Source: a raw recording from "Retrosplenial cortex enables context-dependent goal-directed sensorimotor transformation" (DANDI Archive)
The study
Thirsty head-fixed mice learn to lick for water within 1 s of a 3 ms deflection of one whisker, rewarded only during one of two background noises, which alternate every 20 trials; licking after a 10 ms tone is always rewarded. The authors ask how context changes the flow of cortical activity from sensation to movement.

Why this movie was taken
It is one of many sessions, here a calcium-insensitive control. Awake mouse PB195 carries tdTomato (line inferred; the file says jRGECO1a), so brightness changes reflect blood, movement or stray light, not calcium. One grey panel shows left dorsal cortex through the cleared skull as dF/F: anterior right, lateral up, midline along the bottom; the top right corner is outside the brain. Single cells are not resolved. Pixels 27.8 µm; 200 frames, 0.15 s apart, each averaging 15 raw frames; 0 to 29.85 s. Each pixel's 25th percentile is subtracted; black -2.3%, white +5.3%. No haemodynamic, motion or bleaching correction here. Pink noise (whisker rewarded): whisker deflection at 2.9 s and no-stimulus trial at 18.5 s, both without lick response; whisker deflection at 29.5 s, lick after the clip. Other movements are not listed.

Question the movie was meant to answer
Without a calcium signal, does fluorescence change during the task, where, and when relative to the listed events?

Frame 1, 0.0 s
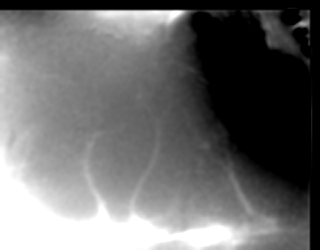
This is the left dorsal cortex of an awake, head-fixed mouse, where neurons carry tdTomato, a red protein that does not report calcium. Sensory, motor and association areas lie beneath surface vessels, and veins run medially toward the sinus at the midline. In calcium-reporter mice, a whisker deflection normally excites the contralateral barrel cortex, and activity can spread to motor areas before licking. Here neuronal firing cannot change the tdTomato signal directly. It can act only through blood, because active tissue dilates its vessels over about a second and haemoglobin absorbs light, or through movement that shifts the brain or stray light. The clip therefore tests how much task-related "activity" such sources could mimic.

At 0.0 s, 2.9 s before the first listed deflection, the signal is already strongly uneven. Posterior and central cortex sits 1 to 2% above its own low baseline, and the midline and posteromedial border exceed +5.3%. The anterolateral quarter to third of cortex, including anterolateral motor cortex, falls to about -2% or below, behind a fairly sharp front that follows no vessel. A front like that suggests shading or altered light from a moving body part, possibly with brain tilt. The draining veins stand out up to about 0.7% brighter than the surrounding tissue, which suggests less blood absorption in them or a small displacement of the vessels. One frame cannot separate these.

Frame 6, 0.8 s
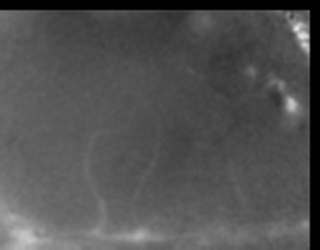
The cortex loses most of its uneven signal within 0.8 s, with no listed stimulus or lick. The excess along the midline, posteromedial border and lateral margin fades mainly between 0.2 and 0.5 s. The anterolateral deficit lasts longer, then shrinks and clears between 0.5 and 0.8 s, leaving most of the tissue near its low baseline, although the posteromedial corner stays near +3%.

Regions of opposite sign therefore converge, and the last step, a rise from below -2.3% in about 0.15 s, is too abrupt for activity-driven arteriole dilation, which usually develops over a second or so. The mouse was probably finishing a movement that had shaded or tilted the brain; the movement itself is not visible. The smooth tissue that reappears beneath the dark area fits a passing shadow. The veins fade too but stay faintly brighter than the tissue, so less blood absorption or slight displacement may persist. The small bright spots near the anterolateral edge are probably local stray light or motion.

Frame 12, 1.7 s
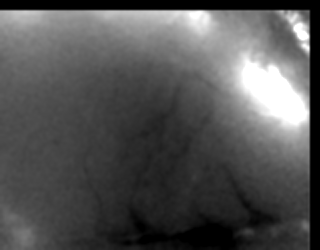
The cortex enters a second disturbance, nearly the reverse of the first, 1.2 s before the first listed whisker deflection. Until 1.2 s the tissue stays near baseline while the veins lose their faint excess and the anterolateral border flickers. Between 1.2 and 1.4 s that border jumps above +5.3% and the lateral margin brightens, as the midline, the posteromedial corner and the medial ends of the veins drop to about -2% or below. The anterolateral patch then enlarges and the veins partly recover. The midline stays low, but the posteromedial corner rebounds above baseline by 1.5 s, so the two do not move as one.

tdTomato cannot be reporting firing here, and a 0.15 s onset is too fast for activity-driven arteriole dilation. The mouse probably moved or braced, tilting the brain or changing the light. In other mice, running, chewing and licking move the brain relative to the skull (PMC12119086). Such strain could also push blood passively into the sinus and veins, increasing absorption there. The movement itself is unseen.

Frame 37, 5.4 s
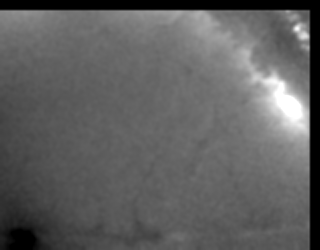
The cortical veins swing from blood-rich to blood-poor before the whisker moves. Between 1.7 and 2.4 s their dark courses turn bright against the tissue, up to about 0.7% for the anterior vein. They brighten as single lines without obvious dark flanks, which favours less absorbing blood over sideways displacement. They probably emptied as strain eased. Recovery is slower: the lateral and anterior segments fade by 3.6 s and the medial ends by about 4.5 s. This fits gradual refilling, though tissue shift may contribute.

A faster rhythm rides on this recovery. The posteromedial corner dips briefly at 2.9, 3.3, 3.9, 4.5, 5.0 and 5.4 s, every 0.45 to 0.6 s, and the medial vein ends dim with it. The dip at 5.4 s reaches about -2%. A drive that regular is more likely breathing, cyclically filling the sinus and veins, than separate movements. A faster heartbeat folded down by the coarse sampling remains possible.

The 2.9 s deflection falls within the recovery. Barrel cortex stays within about 0.1% of its surroundings afterwards, so no focal rise appears. The anterolateral border shrinks through 3.6 s, then jumps back at 4.5 s in one step, probably a small movement. The lateral margin, dark from about 2.1 s, has recovered by then.

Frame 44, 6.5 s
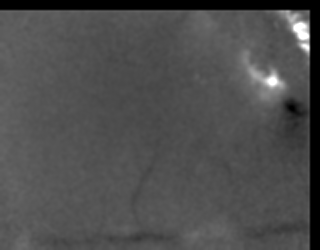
The cortex keeps its fast venous rhythm, with no listed event since the deflection 3.6 s before this interval's end. The middle and anterior veins darken by 5.9 s, weaken at 6.2 s, darken again at 6.3 s and weaken by 6.5 s. The posteromedial deficit follows them, easing until 5.7 s, deepening at 5.9 s, clearing at 6.2 s, returning at 6.3 s and clearing again. With the dip at 5.4 s, the spacing is about 0.45 s, as in the preceding seconds. The veins probably fill and empty as pressure or strain changes, since they lack obvious bright flanks and vary within about 0.15 s, too fast for activity-driven dilation. Breathing is the likeliest drive, although it is not recorded. The middle vein stays dark throughout, so the rhythm rides on a slower refilling.

The anterolateral border behaves differently: it stays bright through 6.0 s, then fades by 6.3 s with no trace of the second dip. It is therefore driven separately. By 6.5 s a bright spot and a dark spot lie near each other there, as expected if light or an edge shifted. Lateral cortex shows no separate focal rise.

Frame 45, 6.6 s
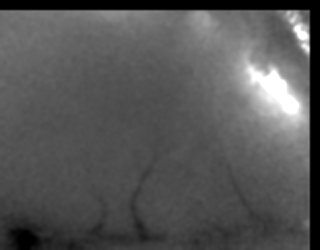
The cortex swings back within 0.15 s into the opposed pattern seen at 1.4 s, again with no listed event. The middle vein darkens most strongly toward the midline, the anterior vein darkens again, and the medial end of the posterior vein joins them. The posteromedial corner falls to about -2% as the anterolateral border expands above +5.3% and the lateral margin brightens. Blood probably backs up from the sinus into its tributaries, while tilt or altered light dominates at the borders.

The venous dips now fall at 5.4, 5.9, 6.3 and 6.6 s, so this one arrives early in the roughly 0.45 s rhythm and coincides with a jump at the anterolateral border. A movement probably adds to, or interrupts, a breathing-like drive; neither is visible. The borders oppose each other again, so the seesaw is real but intermittent. The anterior dark spot at 6.5 s is now saturated bright, fitting a moving edge or shifting light rather than lasting local blood gain. Barrel-containing cortex shows only the broad lateral gradient, with no separate focus.

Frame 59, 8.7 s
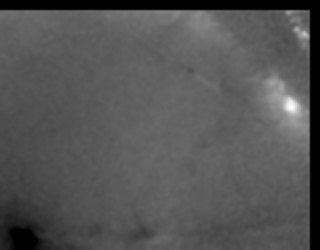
The cortex rebounds from the blood-rich state into a broad, blood-poor-looking one, with no listed event. The venous darkening first peaks at 6.8 s, then has largely vanished by 6.9 s as the anterolateral patch shrinks. By 7.4 s the tissue has risen to nearly +2% and the veins are pale along most of their length, by up to 0.7%; this holds through 7.7 s, then fades by 8.7 s. Pale veins also followed the 1.4 s disturbance. In other mice, running is followed first by a fall in haemoglobin in the large draining veins, before pial blood volume rises (PMC11931294), and GFP brightens by about 1% at running onset (PMC12119086). An unseen movement here could act similarly.

A short, branching vessel between the middle and anterior veins darkens as they pale, then fades with them. It may be an artery dilating while the veins empty or carry better-oxygenated blood, though displacement remains possible. Such opposition argues against altered light as the sole cause.

The rise spans most of the cortex without a barrel focus, so blood could mimic widespread "activity". The posteromedial corner resumes brief dips at 7.5, 8.1 and 8.7 s, each deeper than the last, while the anterolateral border barely changes. The breathing-like rhythm therefore continues beneath the slower rebound.

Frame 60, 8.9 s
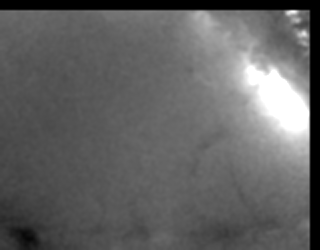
The cortex enters another movement-like disturbance within 0.15 s, 6 s after the deflection and with no listed event. The anterolateral border, a small bright focus at 8.7 s, expands into a large patch above +5.3% with a halo over neighbouring anterior cortex, as in the jumps at 1.4 and 6.6 s. tdTomato cannot report firing, and the onset is too fast for activity-driven dilation, so brain tilt or changed light probably dominates.

The medial side responds differently: the posteromedial deficit shrinks and weakens while the anterior midline and a thin vein running into it darken slightly. The veins and sinus there may be starting to fill, but far less than at 6.6 s, and displacement could contribute. The seesaw between borders therefore fails again, suggesting that each movement strains the brain differently. A short vessel in anterior cortex also darkens; if it is the one that opposed the veins earlier, its darkening alongside a vein weakens the arterial interpretation. Barrel-containing cortex shows no focal rise.

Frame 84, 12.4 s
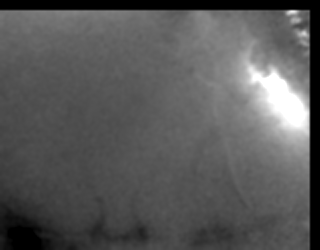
The cortex keeps fluctuating for 3.5 s with no listed event. All three veins darken at 9.2 s while the anterolateral patch is still large, and the anterior vein is still clearly dark along its length at 10.1 s, when the patch has shrunk to a small focus. The veins are therefore probably refilling independently of whatever brightens that border. The tissue dims to baseline by about 9.6 s, then rises by nearly 1 point and the dark courses are gone by 10.7 s, with other veins faintly pale: a weak version of the earlier dark-to-pale aftermath. Dips in the posteromedial corner recur at 9.2, 9.6, 10.1, 10.7 and 11.3 s, so the breathing-like rhythm persists.

The patch jumps to its largest at 10.8 to 11.0 s, shrinks through 12.3 s, and jumps again at 12.4 s, as movement or changing light would produce. Over the same time the posteromedial deficit deepens and the medial ends of the posterior and middle veins are dark from 11.8 s. The anterior vein instead turns faintly pale from 12.0 s, without a clear dark edge beside it, so the veins need not fill together. Barrel-containing cortex shows no separate focus.

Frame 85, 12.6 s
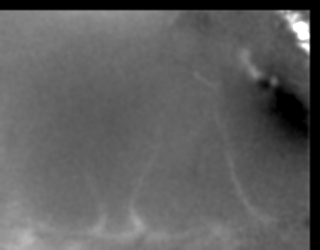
The cortex flips within 0.15 s into the reverse pattern, nearly 10 s after the deflection and with no listed event. This is the largest single step so far. The anterolateral border drops from above +5.3% to below -2.3%, while the posteromedial deficit and dark medial vein ends become brighter than the tissue, much as at 0.0 s. A fall of more than 7 points this fast cannot be tdTomato reporting firing, or slow arteriole dilation. The mouse probably moved, tilting the brain or changing the light; the corner outside the brain brightens too, where cortical blood cannot be the cause.

Three veins and the midline are brighter than the tissue as continuous lines. The anterior vein was already faintly pale and strengthens; the middle and posterior veins reverse from dark to pale at their medial ends. This fits blood draining quickly as strain reverses, although displacement may contribute. Venous paling therefore need not wait the 0.7 s or so seen after 6.6 s. Barrel-containing cortex shows no focal rise.

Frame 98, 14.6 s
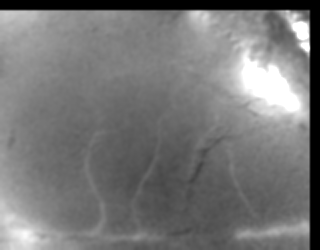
The cortex passes through a disturbance as strong as the one that opened the clip, about 10 s after the deflection and with no listed event. The anterolateral deficit spreads by 12.8 s, nearly clears at 12.9 s, then returns. By 13.2 s nearly the anterolateral third of the tissue falls below -2.3%, along a fairly sharp front that cuts across tissue without following a vessel. Much of the corner outside the brain darkens too, so cortical blood cannot explain it. A moving forelimb or other body part probably shaded the field or altered stray light, though no limb is visible. The brief relief at 12.9 s fits a repeated movement. The posteromedial border and midline simultaneously exceed +5.3%, so brain tilt may add to it.

The shadow is gone by 13.8 to 14.0 s, leaving three veins pale along their lengths and the branching vessel between the middle and anterior veins dark, as at 7.4 s. Venous emptying with arterial dilation would fit, but a pale line beside the dark branch also suggests displacement. Meanwhile the anterolateral border flickers, jumping at 14.1, 14.4 and 14.6 s, and the veins fade by 14.6 s.

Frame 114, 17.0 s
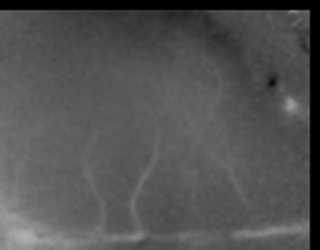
The cortex shows a slower sequence that looks more like blood flow than the earlier jumps, with no listed event. By 15.0 s the veins lose their pallor. Thin branching vessels in central cortex then darken without clear bright edges through 15.8 s as the tissue around them dims by more than 1 point, while the anterior vein's course darkens briefly at 15.2 to 15.3 s. Three veins and the midline are pale again by 16.2 to 16.5 s, still faintly so at 17.0 s. Arterioles probably dilated after the movement near 13 s, adding absorbing blood, before faster flow sent better-oxygenated blood into the veins; vessel type is not identified, and strain could contribute.

The lateral margin behaves separately, flipping from bright at 15.0 s to below -2.3% by 15.6 s, then recovering by 17.0 s. Its smooth gradient ignores vessels, so shading or tilt is likelier than blood. It could nonetheless mimic slow suppression in lateral sensory cortex. The anterolateral patch holds a small focus until 16.8 s, then collapses in one step to a dark and a bright spot. These are almost the same two places as at 6.5 s with their signs exchanged, which favours changing light on fixed structures over a travelling edge.

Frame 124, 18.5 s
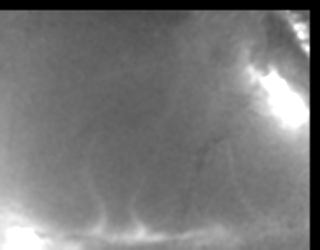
The cortex goes through two movement-like disturbances around the no-stimulus trial at 18.5 s, so none of this can be a response to the whisker. By 17.2 s the anterolateral border falls below -2.3%, and it stays there through 17.7 s. Shading or altered light is likely, because the edge of the corner outside the brain darkens too at first. The posteromedial border initially dims, then exceeds +5.3% at 17.7 s as the medial vein ends pale by about 1%, probably from draining toward the sinus or from strain.

The anterolateral border nearly recovers by 18.0 to 18.1 s and the posteromedial one only partly. Both are above +5.3% at 18.5 s. Simple tilt would not brighten both, so movement probably changes light and brain position together. The dark branching vessel reappears beside the pale anterior vein within one 0.15 s step, too fast for arteriolar dilation; this weakens my earlier arterial reading, and displacement or passive filling fits better. Barrel-containing cortex shows no focus, yet averaging around this trial could mistake the jump for activity.

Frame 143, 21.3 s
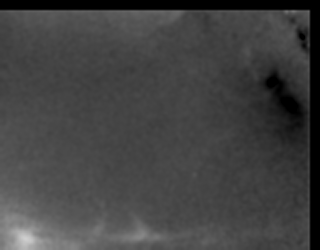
The cortex moves from a fast displacement into a slower, blood-like sequence after the no-stimulus trial, so the whisker cannot be its cause. At 18.9 s small vessels near the collapsing anterolateral patch stand out in relief, dark beside bright, as expected if the brain shifted. Three veins are already pale by then, and the anterior and middle veins grow clearer through 19.4 s without clear dark flanks. The dark branching vessel loses its sharp relief by 19.4 s but remains faintly dark until about 20.0 s, fading with the veins. The veins have therefore probably emptied or carry better-oxygenated blood. Pale veins followed the 6.6 and 13.2 s disturbances by a similar delay, so this aftermath recurs, though not always.

The tissue then dims by roughly 1.5 points between 19.7 and 20.9 s, and the anterior vein turns dark, consistent with refilling.

By 21.3 s the anterolateral border has flipped from bright to below -2.3%, while the lateral margin and medial vein ends brighten. Spots outside the brain darken too, so movement or changed light probably drives this. Barrel-containing cortex shows no separate focus.

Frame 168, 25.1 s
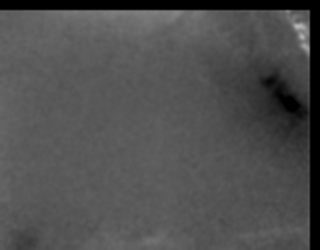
The cortex passes through a sustained disturbance, then a slower blood-like rebound, with no listed event. From 21.9 to 23.1 s a large anterolateral area is below -2.3% while the lateral margin brightens. Spots outside the brain darken too, so shading or a held posture is likelier than suppressed neurons.

By 22.5 s the middle and anterior veins and the anterior midline are dark, probably holding more blood. At 6.6 s veins darkened beside a bright anterolateral border, so the border's sign does not predict venous state. The anterior vein is already faintly pale at 23.1 s, while the midline stays dark.

By 24.4 s three veins are pale along their lengths and the tissue has risen by roughly 1.5 points, without a barrel focus. The branching vessel is dark against them at 23.9 s. This again fits venous emptying or better-oxygenated blood, possibly with arterial dilation, though displacement could contribute. Both tissue and veins largely settle by 25.1 s, as the anterolateral deficit returns.

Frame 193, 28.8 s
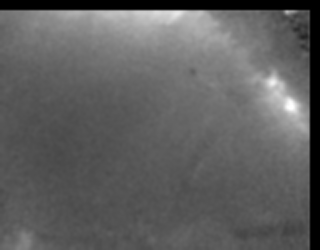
The cortex repeats its blood-poor sequence before the 29.5 s deflection, so the whisker cannot be the cause. As the anterolateral deficit nearly clears by 25.6 s, the posteromedial border brightens and the anterior vein pales. By 26.3 s three veins are pale and the tissue has risen by about 1 point without a barrel focus, probably because movement emptied the veins or faster flow brought better-oxygenated blood. The pallor fades through 27.0 s and is gone by 27.6 s, and the tissue dims by roughly 1 point by 28.2 s, consistent with gradual refilling.

The same courses are thinly dark at 28.2 s, but only briefly: they recover by 28.4 s and dim again, more faintly, at 28.7 s, each time as the posteromedial corner dips. These dips therefore belong to the breathing-like rhythm rather than to a lasting blood-rich state. The branching vessel is again dark against the pale veins, but a short medial piece turns bright as they refill, so either opposite filling or displacement is possible.

By 28.8 s the dark veins vanish while the anterolateral border, which flashed at 27.3 s, is bright again. Its spots reverse sign almost in place, which favours changing light over a shifted edge. The lateral margin has stayed bright and strengthened, a false baseline elevation for the coming whisker trial.

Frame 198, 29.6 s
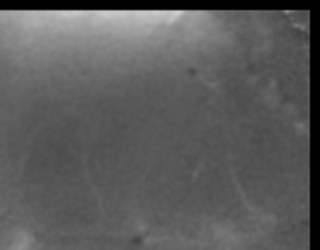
The cortex is already fluctuating when the whisker deflects at 29.5 s. The anterolateral border collapses from above +5.3% at 28.8 s to a faint excess by 28.9 s and becomes a local deficit by 29.4 s, which largely clears by 29.6 s. Its strongest dark spot sits almost where the brightest spot was, supporting changing light over a shifted edge. The anterior vein turns pale by 28.9 s and a more posterior vein follows faintly by 29.4 s, probably as they empty or carry better-oxygenated blood. A small dark spot that appears beside brighter tissue near the midline suggests displacement may contribute.

Between 29.4 and 29.6 s, around the deflection, the midline and posteromedial corner brighten by about 1 point and the anterolateral deficit clears. Central tissue changes by no more than 0.2 points, the bright lateral band does not spread, and no barrel focus appears. The step has the place and size of the recurring breathing-like swings, so it is not evidence of a sensory response. The latest frame covers too little time after the deflection to judge slower blood changes.

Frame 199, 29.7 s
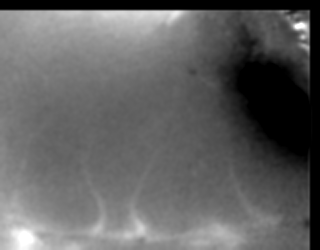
The cortex swings abruptly about 0.2 s after the whisker deflection and before the lick, but the pattern looks like movement rather than a sensory response. A large part of anterolateral cortex drops from near baseline to below -2.3% within 0.15 s, while the posteromedial border exceeds +5.3%. tdTomato cannot report firing, and activity-driven dilation is too slow. Spots outside the brain brighten strongly, so altered light probably contributes. The mouse may be reacting to the whisker or starting to lick, but neither is visible.

The posterior and middle veins pale most near the midline, which fits rapid draining toward the sinus or strain. The remaining tissue brightens modestly without a barrel focus.

A similar flip occurred at 12.6 s without a listed event, so one trial cannot show that the whisker caused this one. If such movements regularly accompany whisker trials, averaging could turn them into false task-related "activity" or "suppression"; slower blood responses fall beyond the clip.

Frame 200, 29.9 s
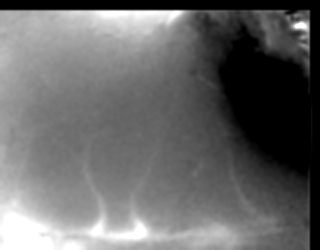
The cortex ends the clip with the movement-like disturbance still growing, about 0.35 s after the whisker deflection and before the lick. The anterolateral deficit spreads posteriorly and toward the anterolateral edge within 0.15 s, with a sharper front that cuts across tissue, much like the 13.2 s event. Shading by an unseen limb or the face is therefore likely, perhaps as the mouse prepares to lick.

The posteromedial border, neighbouring midline and medial vein ends now exceed +5.3%, and pallor extends farther laterally along the posterior vein, which fits continued draining or strain. A short vessel between the middle and anterior veins is also faintly bright; if it belongs to the branching vessel that was dark beside pale veins, this further weakens the arterial reading.

Lateral cortex brightens as a broad margin without a barrel focus. Fluorescence without a calcium signal thus changes by several percent at the borders and by up to about 1% along veins relative to their neighbours, both near and far from listed events; one post-whisker swing cannot establish task locking.

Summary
In this mouse, cortical neurons carry tdTomato, which does not report calcium. Their firing cannot change its fluorescence directly, but blood absorption, brain movement and changing light can. The cortex was never still for long. Fast disturbances, often within 0.15 s, struck the anterolateral border, posteromedial border and midline, for example at 1.4, 6.6, 10.8, 12.6, 17.1 and 29.7 s. Their speed rules out activity-driven arteriole dilation. Unseen movements probably shaded or tilted the brain, most strongly at 0.0 and 13.2 s and again at the end.

A regular rhythm ran beneath these: the posteromedial corner and the medial vein ends dipped together every 0.45 to 0.6 s, probably with breathing. The draining veins also changed more slowly: dark at 6.6 s, pale at 7.4 s, dark at 22.5 s and pale at 24.4 s, probably as they filled and emptied. The tissue rose near 7.4, 24.4 and 26.3 s and dimmed from 19.7 to 20.9 s. No focal rise appeared in barrel-containing cortex.

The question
The movie answers partly. It clearly shows that fluorescence changes without a calcium signal: by more than 7 points at the anterolateral border (12.4 to 12.6 s), by about 1 to 2 points over broad tissue, and by up to about 1% along veins relative to their neighbours. The borders and midline change most.

Many changes have no listed event nearby (6.6, 12.6, 13.2, 25.1 s). Barrel cortex stayed within about 0.2% of its surroundings all clip, including after the 2.9 s deflection; in a calcium-reporter mouse doing this task, the same area rose nearly 2% above its surroundings after a deflection. Both borders were bright at the 18.5 s no-stimulus trial. A large swing followed the 29.5 s deflection (29.7, 29.9 s), before the lick, but resembled earlier events. With two deflections, unlisted movements and an early end, task locking remains untested.

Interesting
1. The posteromedial corner and medial vein ends cycle together about 1.8 times per second through much of the clip, and a rhythm near that rate recurs in another session of this mouse. Breathing may fill and empty the sinus and its tributaries. I am confident of the rhythm and moderately confident of the cause; a faster heartbeat folded down by the sampling is possible. Respiration and heartbeat recordings with faster frames would test this.

2. Three veins pale, often with a tissue rise, after several disturbances (7.4, 24.4, 26.3 s), then refill over a second or more. Blood may leave the veins, as haemoglobin falls early in large draining veins when other mice run (PMC11931294), or faster flow may raise venous oxygenation. Dilation alone should dim tissue, so the rise favours blood loss or light change. Confidence is moderate for the veins and low for the tissue; two-wavelength oximetry with flow imaging would separate these.

3. The cortex enters nearly the same opposed pattern at 0.0, 13.2 and 29.9 s. One stereotyped action, such as forelimb or facial movement, may cause it. I am fairly sure of the recurrence, unsure of the action. Synchronised video and many trials aligned to movement, whisker and lick would test it.

